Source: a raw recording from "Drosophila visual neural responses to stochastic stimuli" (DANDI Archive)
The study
The authors alter ion channel expression in single cell types of the fly's motion-detection circuit and ask how input timing sets the speed tuning of direction-selective T4 (light edges) and T5 (dark edges) cells. Mi1 is one of T4's excitatory inputs.

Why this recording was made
It is one of many flies, with various manipulations and genetic controls, and was not chosen for what it shows. This female overexpresses the potassium channel slowpoke in Mi1. T4 and T5 express GCaMP6f (brighter when calcium rises), imaged by two-photon (930 nm) in the optic lobe of the living fly during a visual stimulus session. Left: fluorescence, fixed contrast. Right: dF/F against each pixel's 25th percentile in this clip, about -53% (black) to +440% (white). The clip covers 0 to 59.69 s, the first 780 of 12762 raw frames, 4 averaged per frame (about 0.31 s, assuming 13 Hz; a header says 3 Hz). The stimulus shown and its times, and the scale, are not recorded. Stripes or uniform flicker are probably stray stimulus light; jumps or black margins may come from motion correction. No structures are labelled; orientation is uncertain.

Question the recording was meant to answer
Where and when does calcium change in T4 and T5 cells during the visual session in a fly with altered Mi1?

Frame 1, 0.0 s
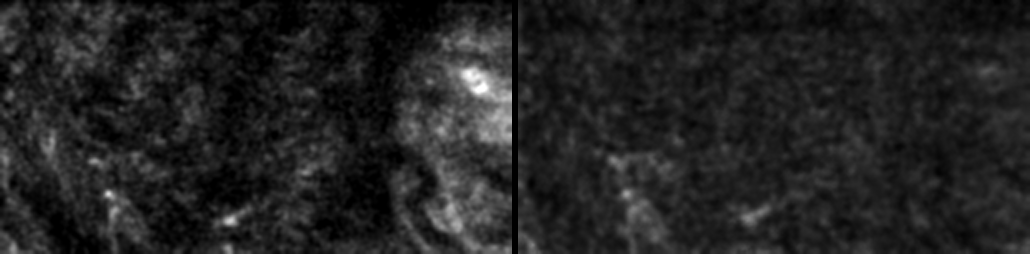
T4 and T5 are the fly's first strongly direction-selective neurons for light and dark edges respectively. T4 dendrites in the medulla compare inputs arriving from neighbouring points in space with different timing, while T5 dendrites do the same in the lobula; both send axons to the lobula plate, where four layers sort four motion directions. Mi1 is a fast, cholinergic input to T4. Slowpoke is a calcium-activated potassium channel, so extra copies in Mi1 probably curtail its depolarisations and change the timing T4 receives; T5, which lacks direct Mi1 drive, should be less affected. GCaMP6f reports the resulting calcium in T4 and T5 together, so brightness alone cannot separate them.

At the start, most of the labelled tissue sits near its resting calcium. The rounded territory at one edge is bright in raw fluorescence yet almost flat in dF/F, and it is lumpy, with round profiles including one dark-cored ring, so it is probably packed with cell bodies. T4 cell bodies lie in the lobula plate cortex (PMC6797552), so the neuropil beside it is probably the lobula plate. Modest elevation is confined to a small patch of fine processes with a bright point, and to a short process nearby, suggesting local activity in a few T4 or T5 neurites. Whether that is stimulus-driven, spontaneous or partly motion is open.

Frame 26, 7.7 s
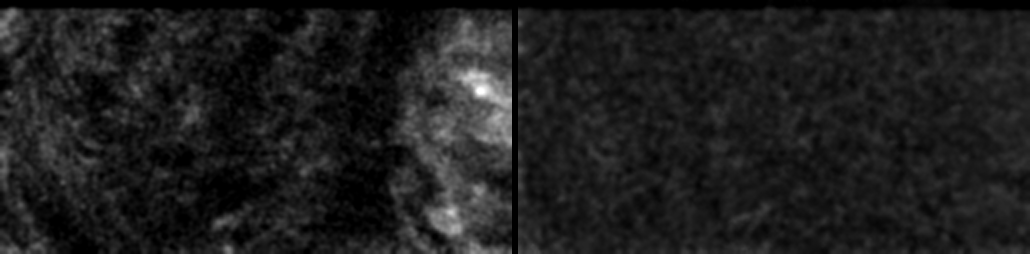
The T4 and T5 neurites settle towards baseline after a brief early flicker of calcium. The fine-process patch and its bright point are gone within 0.3 s, just as a thin bent fibre further in, probably an axon, lights up; that fibre fades by about 1.2 s. This is compatible with calcium being pumped out and GCaMP6f releasing it, since this indicator typically decays within a second. The short neighbouring process dims much more gradually, staying raised past 3.7 s and weak by 7.7 s, so its calcium was briefly sustained or the tissue was still settling into alignment.

Because the recording begins here, the early elevation could be a response to laser or screen onset that then adapted, or the end of a response already under way. The patch vanishes before the main alignment shift at about 1.2–1.5 s, so sideways displacement does not explain its loss, though a focal change might. The territory that probably holds cell bodies stays bright, while its brightest spot loses nearly a fifth of its fluorescence over the interval without any neighbouring response, which looks more like slow settling than signalling. Nothing yet isolates an effect of slowpoke in Mi1.

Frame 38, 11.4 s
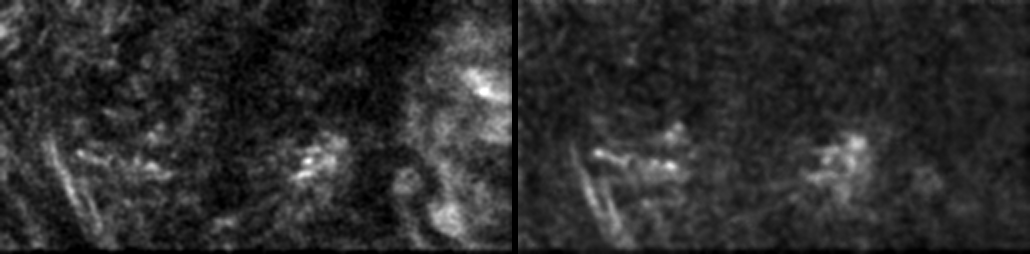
A subset of T4 and/or T5 neurites now takes up calcium abruptly, after staying near baseline until about 10.2 s. Branched processes at the tissue's lower margin light up first, at 10.8 s, with a faint rise beside them. By 11.4 s those have dimmed, and neurites further in are active: two thin parallel fibres, probably axons, a branched process with bright swellings, and a separate compact tuft nearer the cell-body territory. That territory barely moves and changes little in dF/F, so a small alignment shift cannot explain these rises.

The order fits a visual edge sweeping across the retinotopic array, exciting neighbouring columns in turn. The two patches lie at different distances from the probable lobula plate cortex, so they are most simply two lobula plate layers viewing the same region, although dendrites in another neuropil are not excluded. Flicker or spontaneous activity remains possible, as stimulus timing is unknown. Such brief, local signals make a real transient at the recording's start more plausible. T4 and T5 cannot be separated, so slowpoke's effect remains untested.

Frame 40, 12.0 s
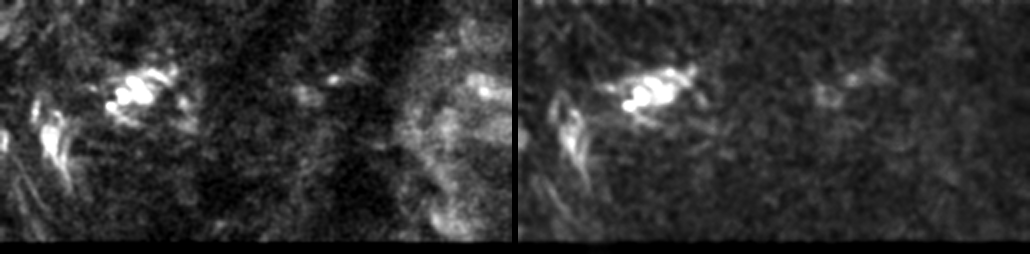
Calcium activity is passing from one set of T4 and/or T5 neurites to their neighbours, and the new set responds much more strongly. Of the two parallel fibres, one brightens sharply at 11.7 s while its partner fades; by 12.0 s a loose bundle further along is active. Beside them, the branched process gives way to large swellings deeper in, which reach the top of the dF/F range. The separate tuft dims, and weaker processes light up beyond it in the same direction.

Both patches advance together while the cell-body territory stays nearly still, so tissue drift cannot explain it. This strengthens the idea of an edge crossing retinotopically ordered columns, with the patches probably being two lobula plate layers that map the same visual region. The swellings are then probably axon terminals, where voltage-gated calcium entry is typically large, with the fibres beside them as the axons feeding them. Their stronger signal could reflect preferred-direction motion or simply better-placed, brighter cells; it says nothing yet about slowpoke in Mi1.

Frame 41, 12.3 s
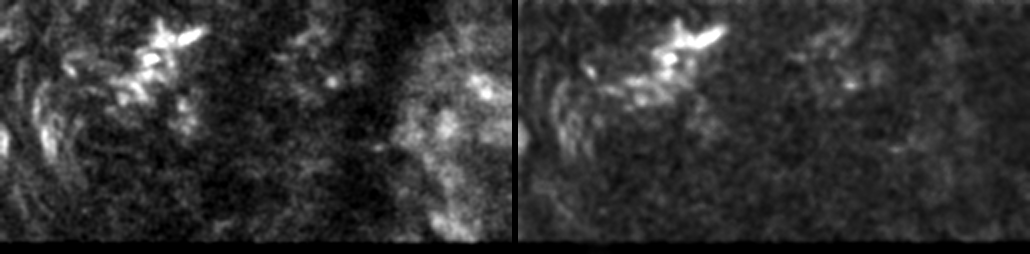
The calcium wave moves on again: the neurites that responded most strongly are already losing calcium while their neighbours further along take it up. The large swellings that reached the top of the dF/F range fall to a modest glow within one 0.3 s frame, and a thick, forked process beyond them becomes the brightest structure. The fibre bundle also dims, leaving faint arcs. In the weaker patch, a diffuse rise appears further out while one bright point persists, so its advance is less clear.

Such brief activation suits T4 or T5 columns excited only while an edge crosses their receptive fields, with the residual glow probably being calcium clearance plus GCaMP6f unbinding. The rounded territory holds its position, arguing against sideways drift, although a small focal shift could alter which swellings are visible. The forked process may be an axon carrying several terminals, or overlapping neurites. With edge speed unknown, this timing cannot reveal slowpoke's effect in Mi1.

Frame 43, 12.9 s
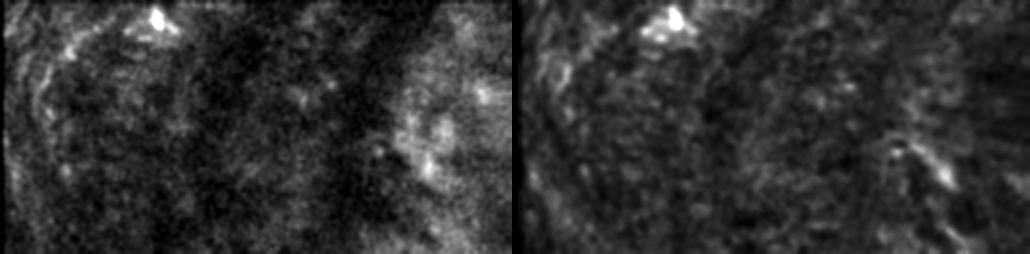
The calcium wave reaches the edge of the imaged area and starts to die away. The forked process and its neighbours merge into one large, strongly active cluster at 12.6 s, then shrink to a single bright point with a dim surround by 12.9 s, while the swellings active earlier are near baseline. The fibre bundle's activity also moves on, leaving a thin arc nearer the cluster, perhaps axons serving the next columns. The weaker patch mostly fades. This fits an edge leaving the receptive fields of the imaged T4 or T5 cells, though activity could continue outside the field.

The cell-body territory, little changed until now, gains a streak along its inner rim from 12.6 s. Its internal bright spots rearrange and the whole territory slides towards the lower margin, so the tissue has moved, and the streak is mostly cell bodies displaced into new places, although a real local rise is possible. That slide runs opposite to the wave, so it cannot have produced the advance. It may still exaggerate the cluster's decline, leaving its decay too uncertain to assign to slowpoke in Mi1.

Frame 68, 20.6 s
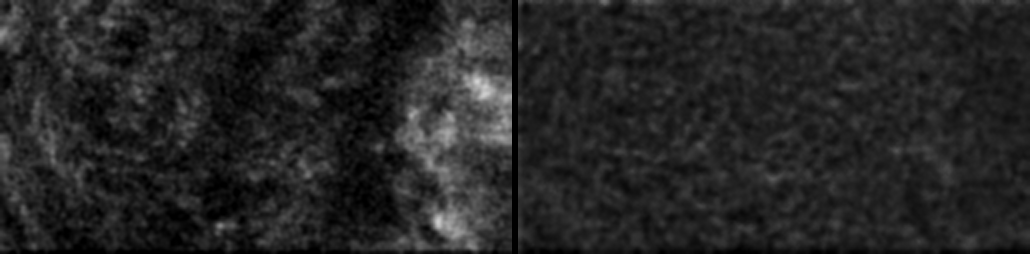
The T4 and/or T5 neurites return to resting calcium and stay quiet, with no second wave apparent. The last active cluster loses almost all its dF/F signal by 14.2 s, leaving only a small spot in raw fluorescence that fades over the next few seconds; the thin arc and the weaker patch are also at baseline. Clearance within about 1.3 s suits calcium extrusion and GCaMP6f unbinding once excitation stops, probably because the edge has left these receptive fields or the stimulus has ended.

The streak along the rounded territory's inner rim behaves differently: it keeps its shape past 16.6 s, is faint by 18.2 s and nearly gone by 20.6 s. This slow fade, together with its adjoining dark bands, makes tissue slowly relaxing back into place more likely than a local calcium rise, though sustained calcium is not excluded. One completed wave without known stimulus timing still cannot reveal slowpoke's effect in Mi1.

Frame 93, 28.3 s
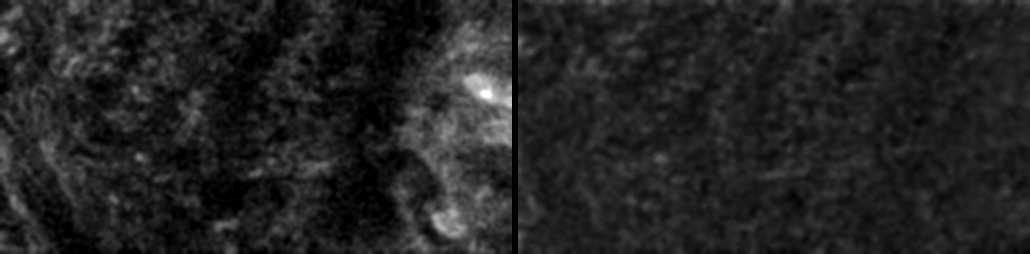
The T4 and/or T5 neurites carry a second calcium wave from the lower margin to the upper one, in the same direction as the first, and return to rest. A faint, isolated rise at the upper margin at 21.8 s fades again before the wave. By 23.1 s a thin lateral fibre and a broad, diffuse band along the lower margin are active. At 23.4 s the band resolves into two strongly active clusters, one beside the fibres and one nearer the cell bodies. The fibre-side cluster hands activity to swellings further in at 23.7 and 24.0 s and reaches the upper margin by 24.6 s, where a long process leads into beaded swellings, perhaps an axon with its terminals. The patch nearer the cell bodies drops out by about 24.0 s. Only short segments remain at 25.8 s, and the tissue is quiet by 27.1 s.

The wave starts about 12 s after the first, takes a similar time to cross and lies at the same distance from the cell bodies, yet lights largely different swellings. This suggests an edge moving the same way again, perhaps with the opposite contrast, which would drive T5 instead of T4 or the reverse. The cell-body territory stays almost flat in dF/F; its internal detail changes by 28.3 s, probably through a small focal shift. Slowpoke's effect in Mi1 remains unresolved.

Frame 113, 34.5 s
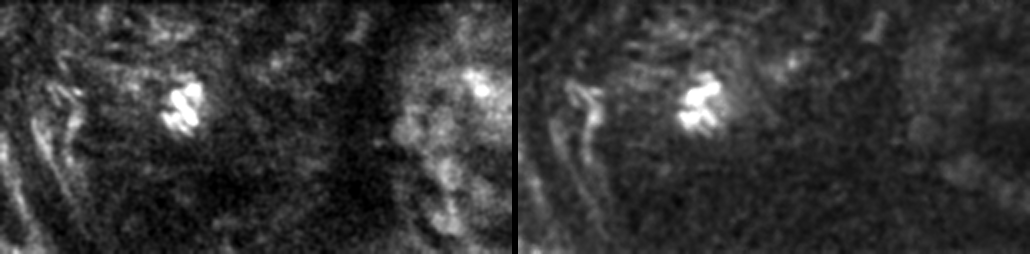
The T4 and/or T5 neurites begin a third bout of calcium activity, this time entering from the upper margin, after resting with only faint fluctuations until about 33.2 s. At 33.5 s a beaded chain, probably an axon with varicosities, and a short segment at the upper edge are active; by 33.8 s that edge reaches the top of the dF/F range, and at 34.2 s a band of fine processes along it has joined in. By 34.5 s the edge has faded, while a branched process and parallel fibres further in are active and a compact, lobed cluster reaches the top of the range amid a weaker, diffuse rise. The cluster's site already held faint labelled processes at rest, which favours real calcium entry, perhaps in terminals, over tissue sliding into view.

Bouts starting near 10.8, 23 and 33.5 s suggest a repeating stimulus, and the shift inward again fits an edge crossing retinotopic columns, now from the opposite side. The cluster lies closer to the cell bodies than the swellings of the first two bouts, as expected if another direction-specific lobula plate layer is being driven. The cell-body territory gains weak dF/F with round spots, which could be somatic calcium or a focal shift. Slowpoke's effect in Mi1 still cannot be judged without stimulus timing or a control.

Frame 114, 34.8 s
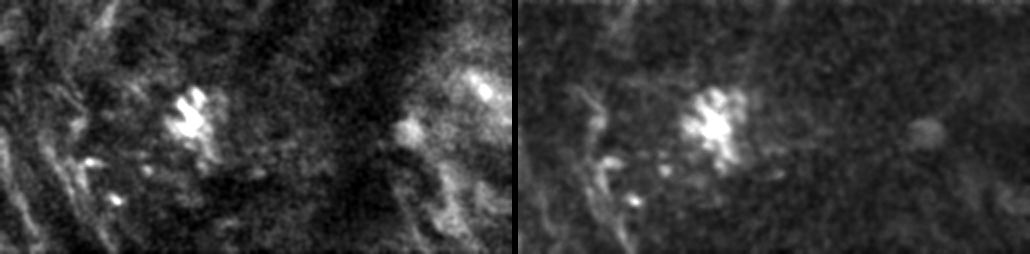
The T4 and/or T5 neurites in this third bout are still strongly active, but calcium has redistributed among them. The lobed cluster stays at the top of the dF/F range while its active lobes extend further from the upper margin and some earlier lobes weaken. Several small bright points appear beyond it, perhaps varicosities or fine branches in neighbouring columns. The branched process dims in its upper arm as segments further along become active, which continues the column-by-column recruitment expected if an edge is crossing the visual field.

One round body at the rim of the neighbouring territory, which looks like a cell body, has about doubled its fluorescence since 34.2 s and now reaches a dF/F near 120%. The pattern around it changes only slightly, so a somatic calcium rise in a cell driven by this stimulus is a reasonable reading. A small focal change is also likely, since some internal detail shifts and the diffuse activity near the cluster disappears; it could sharpen this body and bring other neurites into view. Slowpoke's effect in Mi1 remains unresolved.

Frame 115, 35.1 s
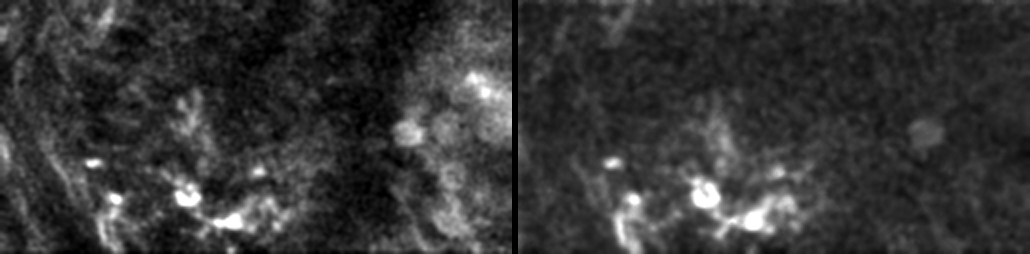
The third calcium bout passes from the lobed cluster to T4 and/or T5 neurites nearer the lower margin. The cluster drops from the top of the dF/F range to a faint residue within one frame, while a horseshoe-shaped swelling and a branched process with a large varicosity, both near baseline before, become strongly active. In the parallel fibres, the upper branched process fades as a segment further down brightens, although two bright points persist.

Fibres and swellings again advance together, as expected if an edge crosses retinotopic columns. The first two bouts ran from the lower margin upward, so this one runs the opposite way, probably driven by opposite motion. Its strongest swellings also lie nearer the cell bodies than theirs did. That fits T4 and T5 axons of opposite preference ending in different lobula plate layers (PMC5582866), though no layer is marked. The horseshoe's dim core could be an organelle excluding GCaMP or a gap between branches.

The cluster's outline remains in raw fluorescence, favouring real calcium decline, though focal change may exaggerate its speed. More round bodies appear beside the bright rim soma, strengthening the case that the territory contains somata. Slowpoke's effect remains unresolved.

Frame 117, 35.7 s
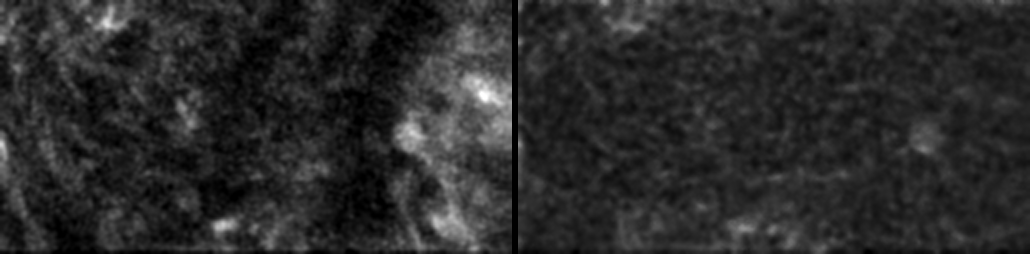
The third calcium bout sweeps out through the lower margin, and the imaged T4 and/or T5 neurites fall almost to rest. At 35.4 s the horseshoe swelling fades to a small remnant while the neighbouring varicosity broadens and branches beyond it, down to the margin, become active; the parallel fibres keep only their lowest segment. By 35.7 s just faint residues remain there, plus a weak one at the upper margin.

Ending where the first two bouts began confirms the opposite direction of travel, and the sweeps each last about 2 s, compatible with edges crossing at similar speed. The edge has probably left these receptive fields, so calcium extrusion and GCaMP6f unbinding dominate. The collapse within one frame is very fast for this indicator, so a focal shift may sharpen it.

The rim soma behaves differently: it dips and partly returns as its sharpness changes, but stays well above its earlier level after the neurites have collapsed. Slow calcium clearance from a cell body would do this, as would a soma that has moved into focus. Slowpoke's effect remains unresolved.

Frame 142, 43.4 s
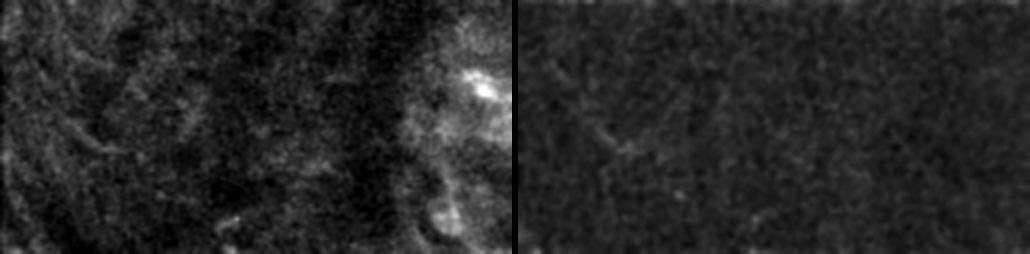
The T4 and/or T5 neurites rest for several seconds after the third bout. Calcium in the last residues along the lower margin is back at baseline by 36.9 s, as expected once excitation stops and extrusion outpaces entry. A weak, diffuse rise in the central neurites at 39.4 s is gone by 40.9 s. It coincides with an alignment shift, so it could be brief displacement or low-level spontaneous activity rather than a stimulus response.

At 43.4 s a thin, bent process, probably an axon, gains faint dF/F in the fibre-rich region and also stands out in raw fluorescence. Bouts have begun about every 11 s, so this could be the first sign of a fourth, but a fibre entering focus would look similar.

The rim soma fades over several seconds, far more slowly than the neurites did, from about 50–65% dF/F at 36–36.6 s to roughly 30% at 39 s and near baseline by 43.4 s. Its neighbours change much less, so slow clearance of somatic calcium is plausible. Its outline also blurs, and a tissue jolt at about 37.5 s briefly disturbs it, so focal drift may contribute. The rest period adds no test of slowpoke in Mi1.

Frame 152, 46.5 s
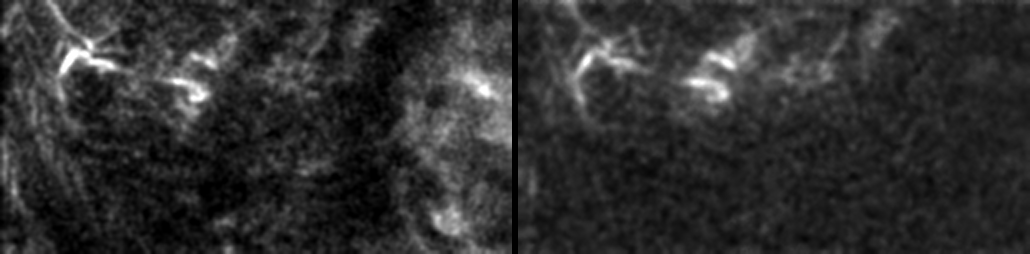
The T4 and/or T5 neurites begin a fourth bout of calcium activity, entering from the upper margin. A short process there lights up at 45.5 s and is joined by 45.8 s by beaded pieces and a faint forked fibre. By 46.5 s calcium is high further in, in a branched process, probably an axon, among the fibres and in two hooked swellings, possibly terminals, with weaker, diffuse patches towards the soma-containing territory. That territory barely moves or changes, so drift is an unlikely cause. The bent fibre at 43.4 s was back at baseline by 44.0 s, so it was not this bout's first sign.

The active sites form a band across the tissue while everything deeper stays at rest, as expected if an edge excites the same retinotopic position in several layers. The direction matches the third bout, and the hooked swellings lie at the same distance from the somata as that bout's lobed cluster, but they are mostly different structures, perhaps the same motion direction with the other contrast. Onsets so far are roughly 10–12 s apart, and 12 s apart for bouts running the same way, which strengthens the case for a repeating stimulus. Slowpoke's effect in Mi1 remains untested.

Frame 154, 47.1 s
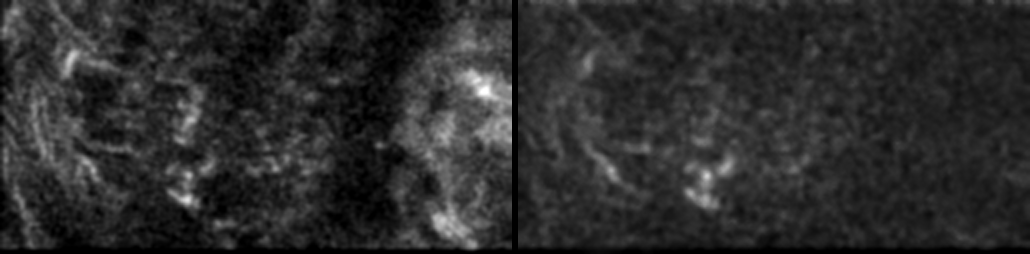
The fourth calcium bout crosses towards the lower margin, handed between T4 and/or T5 neurites within about 0.6 s. By 46.8 s the hooked swellings have lost most of their calcium signal while a compact spot just beyond them, perhaps a terminal, becomes the most active site. Among the fibres, a curved process brightens towards its tip as the upper branches fade. By 47.1 s that spot is near baseline, and a branched, moderately active cluster and another fibre segment have taken over further along. The weaker, diffuse patch nearer the soma-containing territory advances too, more faintly.

Three regions thus shift together in one direction, supporting an edge driving matching retinotopic positions in separate layers and in the axons that supply them. Because the diffuse patch lies nearest the probable lobula plate cortex, it is more likely another layer of terminals, dimmer or less in focus, than a dendritic field, though nothing here labels it. The soma territory stays nearly in place, so sideways drift cannot explain the advance. The lower peak may reflect fewer in-focus or less strongly driven cells; it cannot be credited to slowpoke in Mi1.

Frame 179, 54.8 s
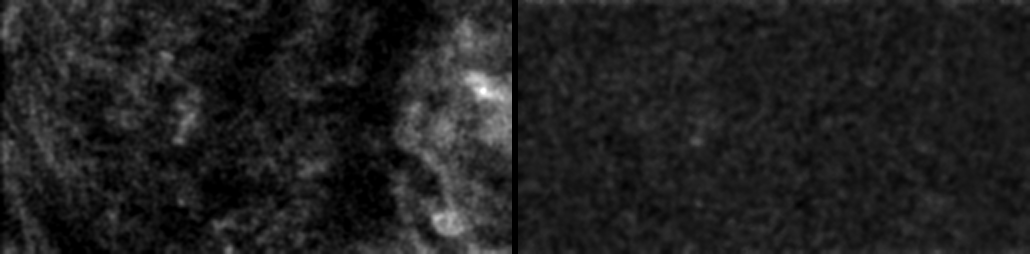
The T4 and/or T5 neurites finish their fourth calcium bout and return to rest. At 47.4 s branches along the lower margin become active as the cluster of 47.1 s fades, and a bundle of parallel fibres on the side away from the somata lights up last, peaking at 47.7 s and largely gone by 48.3 s. These are probably axons, and their late turn suggests they serve columns the edge reaches at the end of its path. By 49.5 s the tissue is at baseline, as calcium extrusion and GCaMP6f unbinding follow the edge's departure. Weak, mottled dF/F at 48.3 s, spread even into the soma territory, coincides with an alignment shift, so it is probably mostly displacement.

Faint spots at 51.1 s and one at 54.8 s are small and isolated, perhaps spontaneous activity or focal flicker. A central process stays visible in raw fluorescence with almost flat dF/F, so the quiet is not simply labelled neurites leaving focus.

If the rhythm holds, a fifth bout should begin near 57–59 s, the exact time depending on the side from which the edge enters. The rest adds nothing about slowpoke in Mi1.

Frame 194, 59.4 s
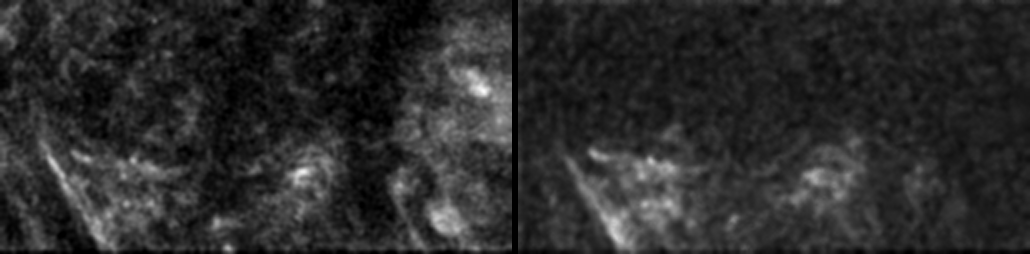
The T4 and/or T5 neurites carry a fifth calcium bout in from the lower margin. After near-rest, with only a faint fibre flickering at that margin from about 57.5 s, small processes there become clearly active at 58.8 s. At 59.1 s a ring of bright swellings and a weaker patch nearer the somata are strongly lit, close to the top of the dF/F range. By 59.4 s activity has moved inward: a straight oblique fibre, probably an axon, a meshwork of branched, beaded neurites beside it and a swirled patch nearer the somata are active, more moderately. All stop at a similar level, and neurites above it stay at rest, as expected if an edge entering from the lower margin reaches matching retinotopic positions.

The pattern closely repeats the first bout. The oblique fibre, the beaded branch and the separate tuft return in the same places as at 11.4 s, 48.0 s earlier, whereas the second bout, which ran the same way, lit different swellings. The same cells are probably being driven by the same stimulus again, with the three bouts between belonging to other stimuli in a repeating set. A slight alignment shift cannot explain so coordinated a rise. Slowpoke's effect in Mi1 remains unresolved.

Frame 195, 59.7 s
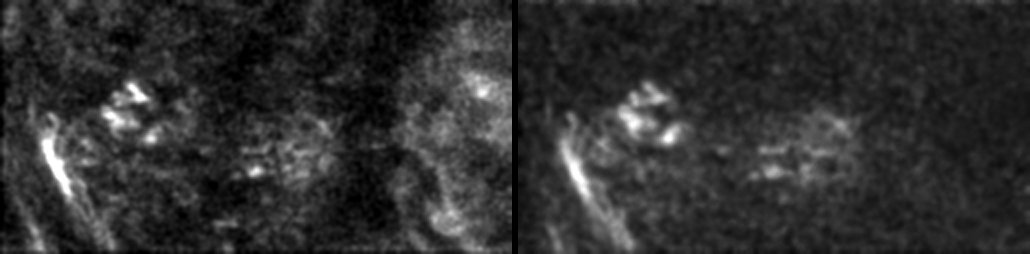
The fifth calcium bout advances inward and intensifies, as T4 and/or T5 neurites hand activity to neighbours within one 0.3 s frame. The beaded meshwork falls to a faint residue while several large swellings beyond it, probably axon terminals, become strongly active. The oblique fibre's peak shifts from near the lower margin to further along, where it or a close neighbour brightens sharply beside a thinner, hooked branch. The patch nearer the somata advances less clearly, its swirl giving way to a diffuse glow with a row of small spots.

The soma territory barely moves, so sideways drift is unlikely, although its rim soma blurs, and focus may exaggerate the changes. The same fibre and the same group of swellings were active at 11.7 s, exactly 48.0 s earlier, so the repeat holds through successive steps of the sweep. That makes a stimulus repeated on a fixed cycle much more likely than spontaneous activity, and shows these cells respond reproducibly. The clip ends mid-response, with slowpoke's effect in Mi1 unresolved without stimulus timing and controls.

